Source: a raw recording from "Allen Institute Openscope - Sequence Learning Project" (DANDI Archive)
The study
Head-fixed mice on a running wheel passively watch three 2 s greyscale natural movie clips (A, B, C) while a two-photon microscope images several visual cortical areas. It asks whether cortical neurons come to predict a learned sequence, and whether this is common to several areas.

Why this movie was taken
It is one of many routine recordings, not chosen for what it shows. It covers repeats 87-97 of 500 of A-B-C, 9 min into a training session, with one earlier training session on record. Awake male mouse 684475, 105 days old, Cux2-CreERT2;Camk2a-tTA;Ai93(TITL-GCaMP6f); primary visual cortex (V1), 170 µm deep. GCaMP6f in upper-layer excitatory neurons brightens when a cell fires. Left: fluorescence, fixed contrast. Right: same field as dF/F against each pixel's median in this clip, black 0% to white +31%, with extra smoothing; flickering speckle is noise. The clip lasts 59.26 s in 142 frames (about 0.42 s apart), each averaging 4 raw frames, so brief events are blurred. Pixels 1.21 µm. Clips run back to back: C at 0.8 s, A 2.8, B 4.8, and so on. Recorded running speed is 0 throughout. Motion-corrected by the authors, whose cell segmentation failed here; no bleaching correction.

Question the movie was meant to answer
Does fluorescence of individual spots change over the minute, where and when, and does any change relate to the clip sequence?

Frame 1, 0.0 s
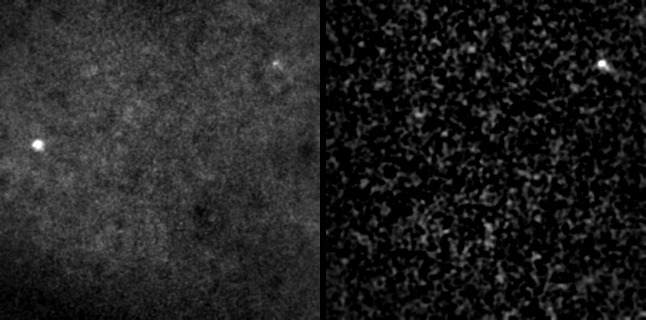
This is layer 2/3 of primary visual cortex in an awake, stationary mouse. Its Cux2-lineage excitatory neurons carry GCaMP6f, and their dendrites and axons intermingle as neuropil. Spikes open voltage-gated calcium channels. Calcium binds the sensor within tens of milliseconds, and the glow outlasts the spikes by several hundred milliseconds, so each averaged frame reports recent firing rather than single spikes. In other V1 recordings, upper-layer cells fire sparsely, each for a few features carried by thalamic and recurrent input. The experiment asks whether repeating A-B-C adds prediction to that drive, so a useful response must recur with a particular clip.

Clip B is in its last second now. One compact source near the right side, about the size of a small soma or part of one, stands well above its own median in dF/F, so that neuron has probably just fired. A much brighter soma-sized spot on the opposite side shows no dF/F excess: it is at its usual level, perhaps a cell with persistently high calcium or sensor, or non-GCaMP autofluorescence. Elsewhere, dim neuropil hides most cell bodies, and faint dF/F clusters cannot be told from noise. One active moment during B does not establish tuning to B.

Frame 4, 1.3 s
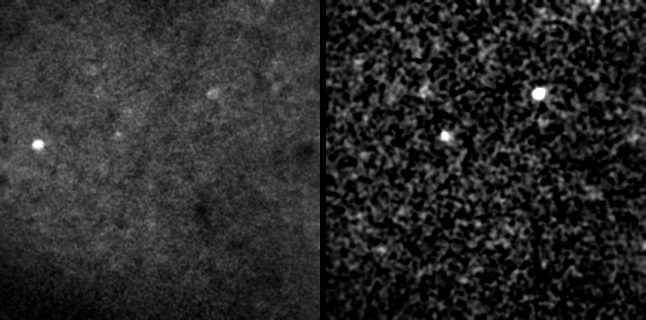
Firing passes from one neuron to others as clip B gives way to C, the sparse, staggered activity expected of layer 2/3. The source active at the start drops back to near the noise within one frame; its burst had probably ended, letting pumps and exchangers clear calcium from the cytosol.

Around the B-to-C switch at 0.8 s, a second source left of centre brightens abruptly. By 1.3 s it has shrunk but still exceeds its median, as expected when GCaMP6f decays after a short burst. A third source, up and to the right of it, then rises. It is broader and faintly ring-like in fluorescence, suggesting a soma with sensor excluded from its nucleus.

The third rise fits a response to early C; the second is too close to the switch to assign, since each frame blurs several hundred milliseconds. Chance spontaneous firing could explain either. The constantly bright spot still shows no dF/F excess.

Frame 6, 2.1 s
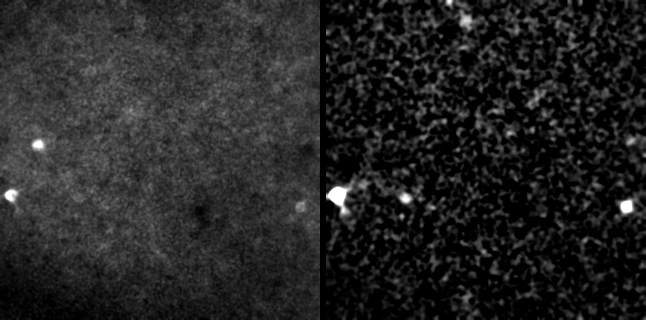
A different set of neurons is active about a second into clip C, and the two that fired around its onset have fallen silent. The second source is lost in noise by 1.7 s. The third, ring-like soma stays elevated through 1.7 s and is near its median by 2.1 s, which fits a brief burst followed by calcium clearance.

A neuron at the left margin goes from undetectable to the strongest response so far within one frame, probably a burst of several spikes. Short extensions leave its soma, probably proximal dendrites where backpropagating spikes also admit calcium. The constantly bright spot beside it has not moved, so tissue shift is an unlikely cause. A smaller source to its right began rising a frame earlier, so it is probably a separate cell or process. On the far right, a dim, ring-like soma also turns on.

Near-simultaneous firing could reflect shared drive from C or coincidence; only recurrence in later C presentations would separate them.

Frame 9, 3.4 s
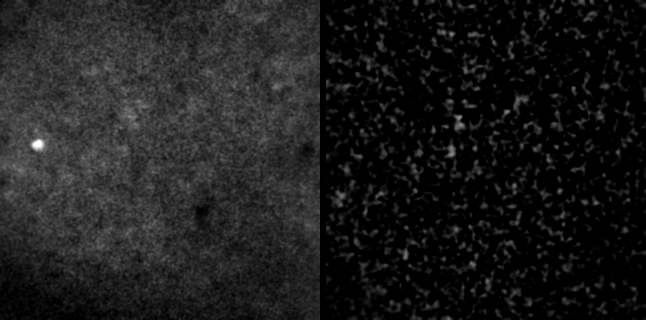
The late-C burst ends, and the calcium it left is cleared across the C-to-A switch at 2.8 s. The left-margin neuron fades stepwise: still strong at 2.5 s, weak at 2.9 s, near its median by 3.4 s. This fits pumps and exchangers lowering cytosolic calcium as GCaMP6f releases it, with little further firing. Its extensions disappear first, perhaps because thin dendrites clear calcium faster for their volume, though their weaker signal would also reach the noise sooner. The far-right soma and the smaller source have nearly vanished by 2.5 s, probably after fewer spikes.

The diffuse dF/F haze also drops after 2.1 s, which could mean less neuropil activity or a slight brightness or focus change.

At 2.9 s, a short, elongated source right of centre brightens for one frame, possibly a dendritic segment. Its timing overlaps the switch, so it cannot be assigned to A. No soma clearly responds to early A by 3.4 s.

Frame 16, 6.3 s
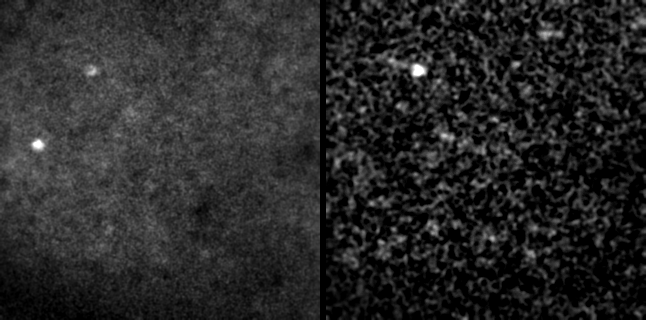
Layer 2/3 stays quiet through most of clip A, then two neurons fire strongly but separately during B. Around the middle of A, a small source on the right is weakly raised for two frames (3.8 and 4.2 s), and one below and right of the constantly bright spot for one (3.8 s), perhaps after one or a few spikes each. A far-right source follows at 4.6 s, just before the switch. A soma at the left margin brightens sharply at 5.5 s, about 0.7 s into B, and is nearly gone a frame later, as expected after a short burst. It lies about 35 µm from the strong late-C responder, so it is a different cell, and that responder's preference for C remains possible.

By 6.3 s an upper-left neuron, barely visible at rest, has become the brightest dF/F source. A faint process reaches away from it, possibly a dendrite also loaded with calcium. Its abrupt onset indicates fresh firing, but one B presentation cannot show tuning.

No strong right-side source returns at the matching phase of B, which weakens any B-locked reading of the first event. Haze rises after 5.5 s, from either neuropil activity or a brightness or focus change.

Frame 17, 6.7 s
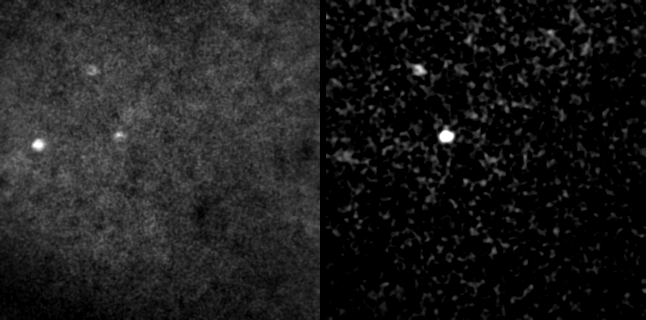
Firing shifts from the upper-left neuron to one left of centre as clip B ends. The upper-left cell falls to a modest dF/F within one frame, so its burst has probably stopped while GCaMP6f still reports leftover calcium. Its dimmer soma now looks ring-like, consistent with sensor kept out of the nucleus, and its faint process is lost in noise.

The newly active neuron becomes the strongest responder, at a spot where a weak patch at 6.3 s may have been its first spikes. It rises while the surrounding haze falls, so a general brightness change cannot explain it.

This appears to be the source that brightened at 0.8 s, one 6 s cycle earlier. If so, it is the first candidate for a sequence-locked response. Frame averaging straddling the 6.8 s switch leaves late-B drive and C onset hard to separate. If the earlier patch is real, firing began before C, which would fit late-B features or anticipation equally well. Two matches could still be chance.

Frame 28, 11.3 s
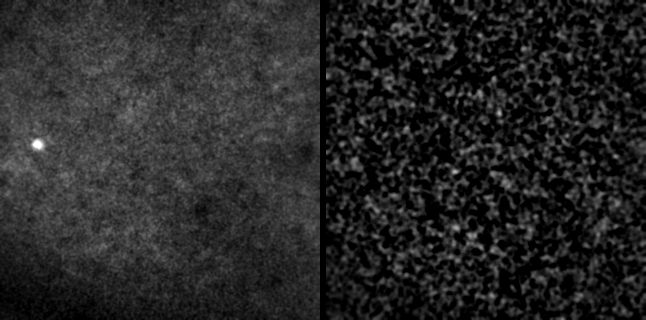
The neuron that fired near the B-to-C switch falls silent, and layer 2/3 returns to sparse activity. By 7.6 s its dF/F is at noise level, as expected after a short burst. The neuron that answered early C at 1.3 s now fires again, 0.8 s into C; it is weaker and more compact but in the same place, so an early-C preference becomes a second candidate for clip-linked firing. An elongated source near the upper edge rises with it, perhaps a dendrite or obliquely cut cell.

By 8.4 s both are quiet and a different, faintly ring-like soma, up and to the right of the constantly bright spot, is moderately active. The left-margin neuron, still strong at the matching phase of the previous C, is absent, which argues against a reliable late-C response.

During A only weak patches appear, again without a strong responder. One, at 9.7 s, lies below and right of the constantly bright spot, where a source also rose at 3.8 s, at nearly the same phase of A. At 11.3 s, early in B, haze rises without a distinct active soma. It was also slightly raised at 9.2 s, in A, so B-driven neuropil is not the only explanation; brightness or focus could shift too.

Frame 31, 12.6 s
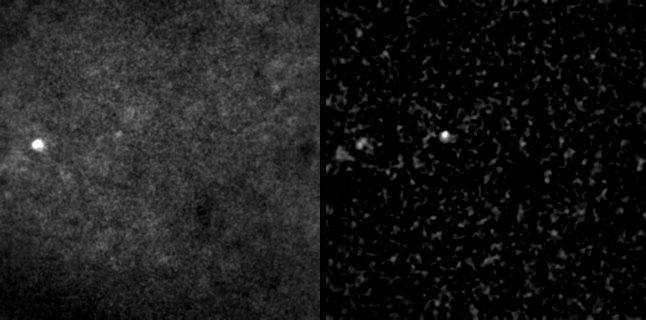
A neuron left of centre fires again as clip B ends, now in the third consecutive cycle. It rises from noise level at 12.2 s to the strongest responder at 12.6 s while the surrounding haze falls, so a general brightening cannot explain it. Its position matches the source seen at 0.8 and 6.7 s, which strengthens the case for a sequence-locked response. The 12.6 s frame lies close to the 12.8 s switch, so late-B drive is the simplest reading; anticipation or C onset is not excluded. No precursor shows at 12.2 s, unlike the weak patch at 6.3 s.

Before it, an upper-right neuron fires briefly about 1.4 s into B and is nearly gone a frame later. It occupies the spot that was active at 0.0 s, 1.2 s into an earlier B, so it may prefer a feature of mid-to-late B, although it stayed silent in the B clip between.

The constantly bright spot now shows a modest dF/F excess, from calcium or a slight focus shift. Haze again rises in B and drops near its end, though its earlier rise in A argues against B alone.

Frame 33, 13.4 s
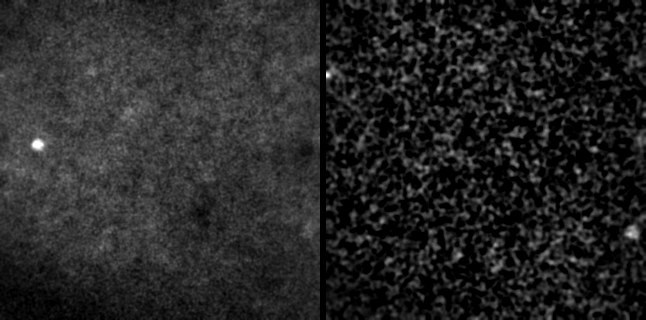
The repeating left-of-centre neuron stops firing almost as soon as clip C starts. By 13.0 s only a weak, diffuse patch remains, and by 13.4 s it is lost in noise. Such rapid calcium clearance suggests a short burst confined to the B-to-C transition, not a response sustained through C.

Other cells show only modest activity. At 13.0 s the upper-right neuron that fired at 12.2 s brightens again for one frame, probably after one or a few further spikes, so its firing is not strictly confined to B. By 13.4 s, about 0.6 s into C, a far-right source rises moderately. It lies some 30 µm from the soma active at 2.1 s, so it is a different cell and says nothing about that cell's clip preference. A spot at the extreme left edge also appears, but it is cut by the border, where residual motion could mimic firing. The early-C neuron of 1.3 and 7.6 s shows no clear response this time.

The constantly bright spot and its neighbouring patch lose their excess together, so local focus remains as plausible as calcium. Haze now rises in early C, further evidence that it is not B-specific.

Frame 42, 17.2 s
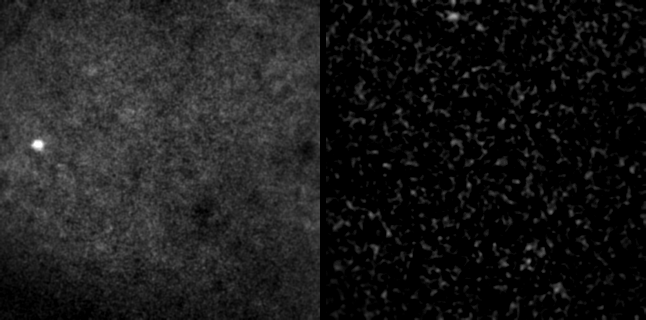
Three layer 2/3 neurons fire together in late C, then fall silent before A begins. The left-margin neuron starts first, at 13.9 s, 1.1 s into C. At 14.3 s strong dF/F appears in it, in a cell up and right of the constantly bright spot and in one right of centre. All three are at or near noise level by 14.7 s, suggesting short bursts; a brief focus shift might contribute, since haze falls too.

The left-margin cell sits where the strong responder of 2.1 s was, also late in C. Its absence in the C clip between makes it an unreliable responder rather than a non-responder. The second cell lies about 23 µm from the soma seen at 8.4 s, so these are two neighbours and neither has yet repeated.

A again recruits little: two weak sources at 16.0 s, amid haze that soon fades. One, below and right of the constantly bright spot, is the site that rose about 1 s into the two previous A clips, so a faint A-linked response is possible. Early in B, at 17.2 s, a small elongated source is modestly active near the upper edge, well away from the one seen in C at 7.6 s.

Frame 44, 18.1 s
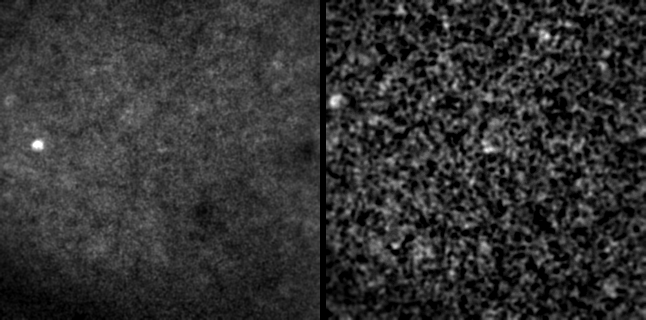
A few layer 2/3 neurons become active in the second half of clip B, after a quiet start. The elongated source near the upper edge is lost in noise by 17.7 s, consistent with weak, brief activity. By 18.1 s, 1.2 s into B, a soma at the left edge rises clearly from noise within one frame. Its faint ring in fluorescence fits calcium-loaded sensor in the cytosol around a dark nucleus. Smaller sources near the centre and toward the upper right brighten too, probably after fewer spikes.

The upper-right source is not the neuron active at 0.0 and 12.2 s: it lies more than 70 µm from it, and that neuron shows nothing clear at the phase of B where it fired before. Its case for a B-linked response is weakened.

Haze also rises across the whole field, to its highest level so far, as it did in the two previous B clips. This could be shared visual drive to neuropil, but its rises in A and C, and a possible focus or brightness change, keep that uncertain. The general lift makes the smaller sources less secure than the left-edge soma.

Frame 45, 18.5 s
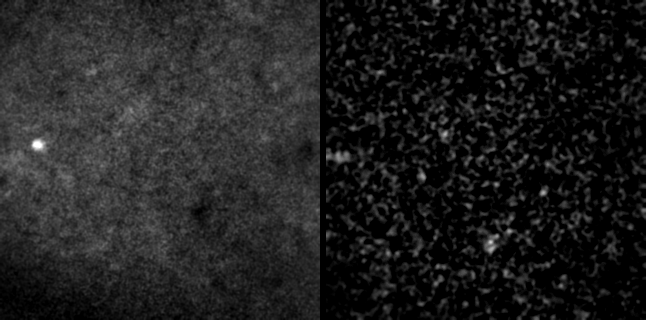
Layer 2/3 loses much of its diffuse signal as clip B nears its end, and the neurons active a moment ago fall quiet. The left-edge soma, central source and upper-right source all sink to noise within one frame, which fits brief firing followed by calcium clearance, although the field-wide drop makes their decay look faster.

Haze has now fallen in the last part of B in three consecutive cycles. That could be neuropil drive tied to late B, but stimulus-screen light reaching the detector could produce the same rhythm.

A source below centre becomes the clearest responder, probably a neuron that has fired modestly. It stands out despite the general dimming, and a faint patch there at 18.1 s may be its onset. A weak patch beside the left margin, below the silenced soma, is less secure.

Left of centre there are only weak spots, so the repeating neuron has not clearly fired. Its earlier peaks came slightly later in the cycle, so the next frame is the fairer test.

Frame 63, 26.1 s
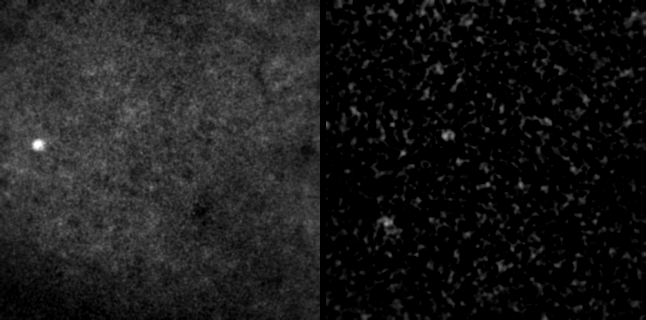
Layer 2/3 replays its C-linked firing in order. At 18.9 s, on the B-to-C switch, the repeating left-of-centre neuron saturates the dF/F scale, and at 24.8 s it does so again, making five switches in a row. The match strengthens sequence locking, but late-B drive, anticipation and C onset remain unseparated. After 24.8 s a decaying remnant lasts to 26.1 s, suggesting a larger burst or some later firing.

Within C, the early-C neuron above and right of centre fires at 19.3-19.8 s, as at 1.3 and 7.6 s, and weakly at 25.6 s. At 20.2 s, 1.3 s into C, the left-margin neuron, the smaller source to its right and the far-right soma burst together, the same trio as at 2.1 s. Shared drive from a feature of C now explains them better than coincidence, although none fires clearly at that phase in the next C.

A neighbour about 23 µm from the early-C neuron bursts at 22.3 s, 1.4 s into A, where a weak patch rose at 16.0 s. It is the first strong soma response during A. A small right-side source rises just before it, at 21.9 s, as at 3.8-4.2 s.

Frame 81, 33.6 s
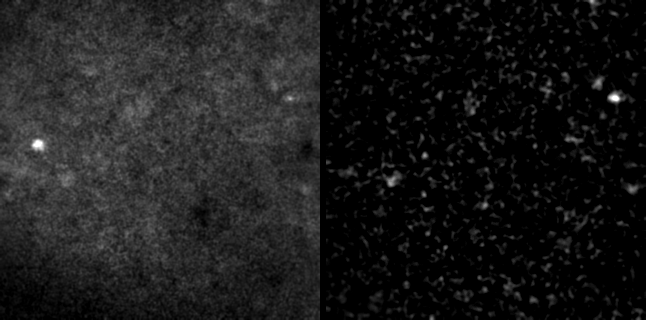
Layer 2/3 fires most strongly in C, in the same order as before. The repeating left-of-centre neuron responds at 30.7 s, just before the switch, its sixth consecutive one; only a weak patch is left at 31.1 s as calcium clears. The early-C neuron fires at 31.5 s. By 31.9 s, 1.0 s into C, the left-margin neuron, the smaller source to its right and the far-right soma rise together, the first and last staying bright to 32.4 s. This is the left-margin cell's fourth late-C burst and the trio's third joint one, which suits shared visual drive with unreliable responses, since the previous C left them silent.

A recruits its own cells. A neuron below and right of the constantly bright spot fires at 27.7 s, 0.8 s into A, much more strongly than at 3.8, 9.7 and 16.0 s but at nearly the same phase. Beside the far-right soma, a separate source is raised at 27.3, 28.6 and 33.6 s, all in A, but also weakly in late C. At 33.6 s, 0.7 s into A, a compact upper-right neuron fires strongly.

In B, one source just above the repeating neuron and another below and right of centre respond at 30.3 s.

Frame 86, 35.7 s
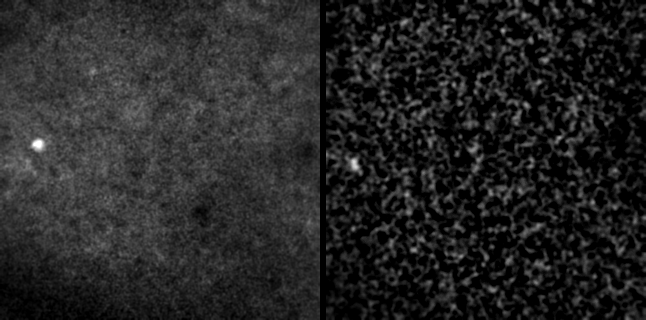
A far-right neuron now fires strongly in late A, then falls silent as B begins. It was weakly raised at 33.6 s and saturates the dF/F scale at 34.5 s, 1.6 s into A. It is still bright across the 34.9 s switch and gone by 35.3 s, as expected if spiking stops and pumps clear the calcium. It stands out while the haze is low, so a general brightening cannot explain it. It is the source raised during A at 27.3 and 28.6 s, and a weak rise there at 4.6 s also came in late A, so its case for A-related drive strengthens, though its weak late-C signal still argues against strict selectivity.

The upper-right neuron active at 33.6 s fades through 34.0 s, consistent with a short burst. Weak left-side sources appear near the margin, one at 34.0 s in A and another about 12 µm from it at 35.7 s, 0.8 s into B. The second lies roughly 24 µm from the early-B responder of 5.5 s, so that response has not recurred.

Haze rises again in B, which still could reflect neuropil drive or stimulus-screen light.

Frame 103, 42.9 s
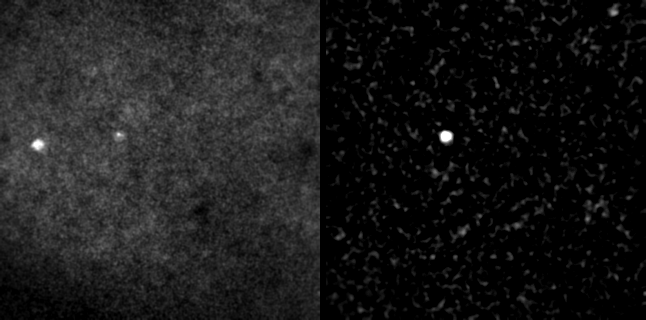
Sequence-linked firing recurs in layer 2/3 in each part of the cycle. The repeating left-of-centre neuron saturates the dF/F scale at 42.9 s, on the B-to-C switch, its seventh clear response there. It is silent at 41.6 s, 0.7 s into B, and peaks while haze is low, so general brightening cannot explain it. At 36.6 and 37.0 s, spanning the previous switch, it shows nothing, so it skipped that cycle, its first miss here. Late-B drive, anticipation and C onset remain unseparated.

The early-C neuron above and right of centre fires strongly at 37.4-37.8 s, 0.5-0.9 s into C, as in most earlier C clips. It falls quiet as the left-margin neuron bursts at 38.2 s, its fifth late-C response, again with a weaker far-right soma, supporting shared visual drive. A separate source just beside that soma is raised at 39.5 s, stronger at 40.3 s and still up at 41.2 s, just into B, making a third consecutive A clip with activity there. Such staggered timing fits clip-feature tuning without requiring learned prediction. In B, a small paired source below centre is only modestly active at 41.6 s.

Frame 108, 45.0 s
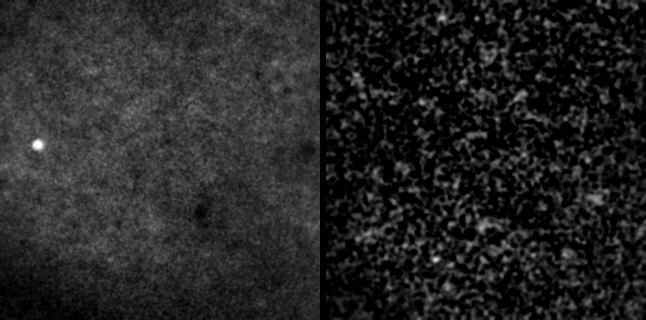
The repeating left-of-centre neuron again confines its firing to the B-to-C switch. From saturating dF/F at 42.9 s it drops to a small remnant at 43.3 s and to noise by 43.7 s, the same fast fall seen after 12.6 s. Spiking probably stopped within a few hundred milliseconds, so C itself does not keep the cell active.

C then recruits others in turn, mostly weakly. A source at the far-right border brightens at 43.7 s for one frame. The same border spot rose 0.7-0.9 s into C at 1.7 and 25.6 s, so clip-linked firing is likelier than residual motion. The early-C neuron is only faintly raised at 43.7 s. A soma more than 25 µm from it, nearer the centre, is moderately active at 44.1 s, 1.2 s into C, and fades by 44.6 s; it also rose early in A at 39.1 s, so it is not C-specific. A small lower-left source is weakly raised at 44.6 s, where one rose in C at 26.1 s.

The left-margin neuron stays silent through late C, so its clip preference, if real, is unreliable: even a repeated stimulus does not always bring it to threshold. Haze rises just after A begins, without a strong responder.

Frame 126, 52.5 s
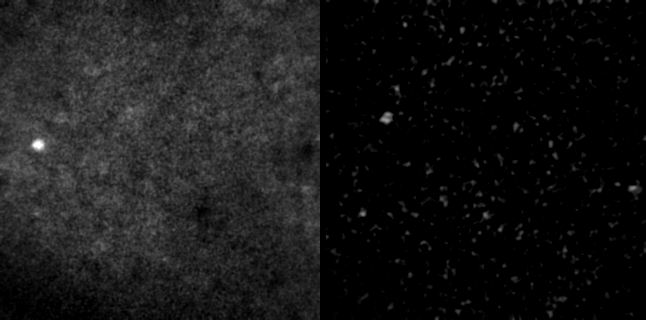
The repeating left-of-centre neuron gives its eighth clear response at the B-to-C switch, in the cycle right after its last. It is silent at 47.5 s, saturates the dF/F scale at 48.8 s, and is at noise level by 50.0 s, so calcium again enters briefly and is cleared before late C. The frame falls on the switch itself, so late-B drive, anticipation and C onset remain unseparated. Within B, the upper-right neuron of 0.0 and 12.2 s rises modestly at 47.9 s, and a lower-left cell bursts at 48.3 s. The early-C and left-margin neurons both skip this C.

A-linked firing is now clearer. The neuron below and right of the constantly bright spot fires at 45.8 and 51.7 s, 0.8-0.9 s into A, as at 3.8, 9.7, 16.0, 27.7 and 33.6 s. The far-right source fires at 46.7 s, near the end of A, and again at 51.7 s. Haze was high early in the previous A and low later in it, so it may follow the clip.

A soma above and right of the constantly bright spot bursts at 52.1 s and is fading by 52.5 s. It lies apart from the somata active there at 8.4 and 14.3 s, so it has not repeated.

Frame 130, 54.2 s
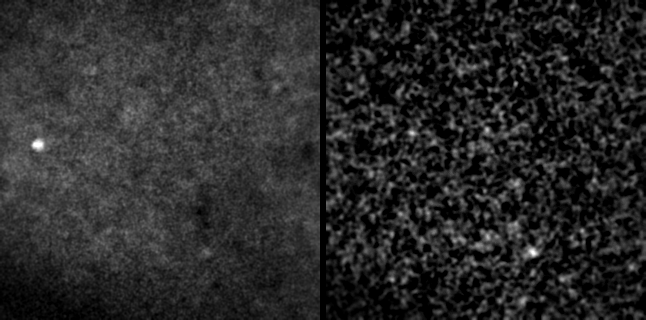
Layer 2/3 goes quiet across the A-to-B switch at 52.9 s, then recruits one clear neuron in the second half of B. The two late-A sources stop: the far-right one is gone by 53.0 s, while the soma above and right of the constantly bright spot leaves a weak remnant before reaching noise by 53.4 s, as expected when calcium is cleared after a brief burst.

At 54.2 s, 1.3 s into B, a compact source below and right of centre rises from noise within one frame and is also visible in raw fluorescence, so it probably fired. It sits exactly where a source fired at 30.3 s, at nearly the same phase of B, making it a tentative B-linked candidate; the below-centre sources of 18.5 and 41.6 s lie elsewhere and are other cells. The upper-right neuron shows no clear response at the phase it marked at 0.0, 12.2 and 47.9 s, so its preference, if real, is unreliable.

Haze climbs from 53.4 s and jumps at 54.2 s, close to its phase at 18.1 s. This supports clip-following neuropil drive or screen light, without separating them.

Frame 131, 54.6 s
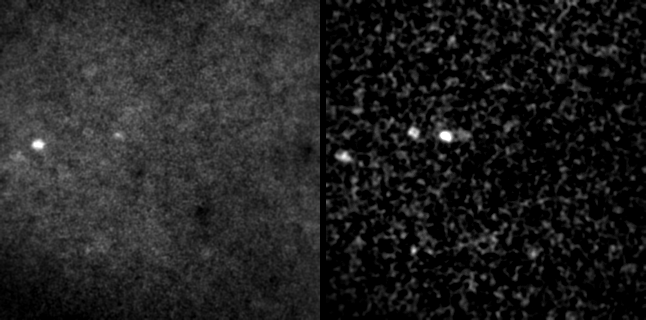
The repeating left-of-centre neuron fires at the B-to-C switch for a third consecutive cycle, its ninth clear response at ten switches. From no distinct signal at 54.2 s, it saturates the dF/F scale at 54.6 s and stands out in raw fluorescence, indicating fresh spiking. The frame falls at the 54.9 s switch, so late-B drive remains the simplest reading, with anticipation and C onset not excluded. A faint patch beside its soma may be a process or a weakly active neighbour.

Two other neurons join it. One, well to the right of the constantly bright spot, shows a dF/F ring, direct support for calcium-loaded cytosol around a sensor-poor nucleus; a weak patch there at 54.2 s suggests earlier onset. It is about 30 µm from the soma that fired in late A at 52.1 s, so it is a different cell. The other lies near the left margin, away from the late-C responder.

The below-centre source fades to a remnant, consistent with calcium clearance after brief firing. Haze drops in late B again, so a general brightening cannot explain the new responses.

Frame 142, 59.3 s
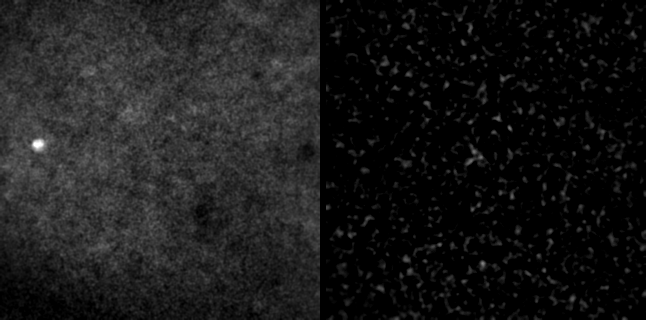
Layer 2/3 hands activity from C-active to A-active neurons, then falls quiet early in B. The repeating left-of-centre neuron stays bright at 55.1 s and keeps only a faint remnant by 55.5 s. The early-C neuron above and right of centre saturates dF/F then, 0.6 s into C, and the left-margin neuron follows at 55.9 s, 1.0 s into C, its sixth late-C response, with the smaller source beside it but without the far-right soma. Both are silent or nearly so by 56.3 s.

At 57.2 s, 0.3 s into A, a neuron about 10 µm from the early-C cell fires strongly, stays bright at 57.6 s and leaves a remnant at 58.4 s. The bright spot stays put, so these are probably two touching cells. The A-active neighbour of 22.3 s is a third, some 30 µm away, faintly raised at 58.4 s. Adjacent cells with different preferences fit mouse V1's known intermixed tuning.

Over the minute, the switch-locked neuron best supports clip-locked firing. In a recording from this mouse four days later with clips in random order, it appears to fire late in B whether C, A or grey follows, which favours late-B drive over prediction of C.

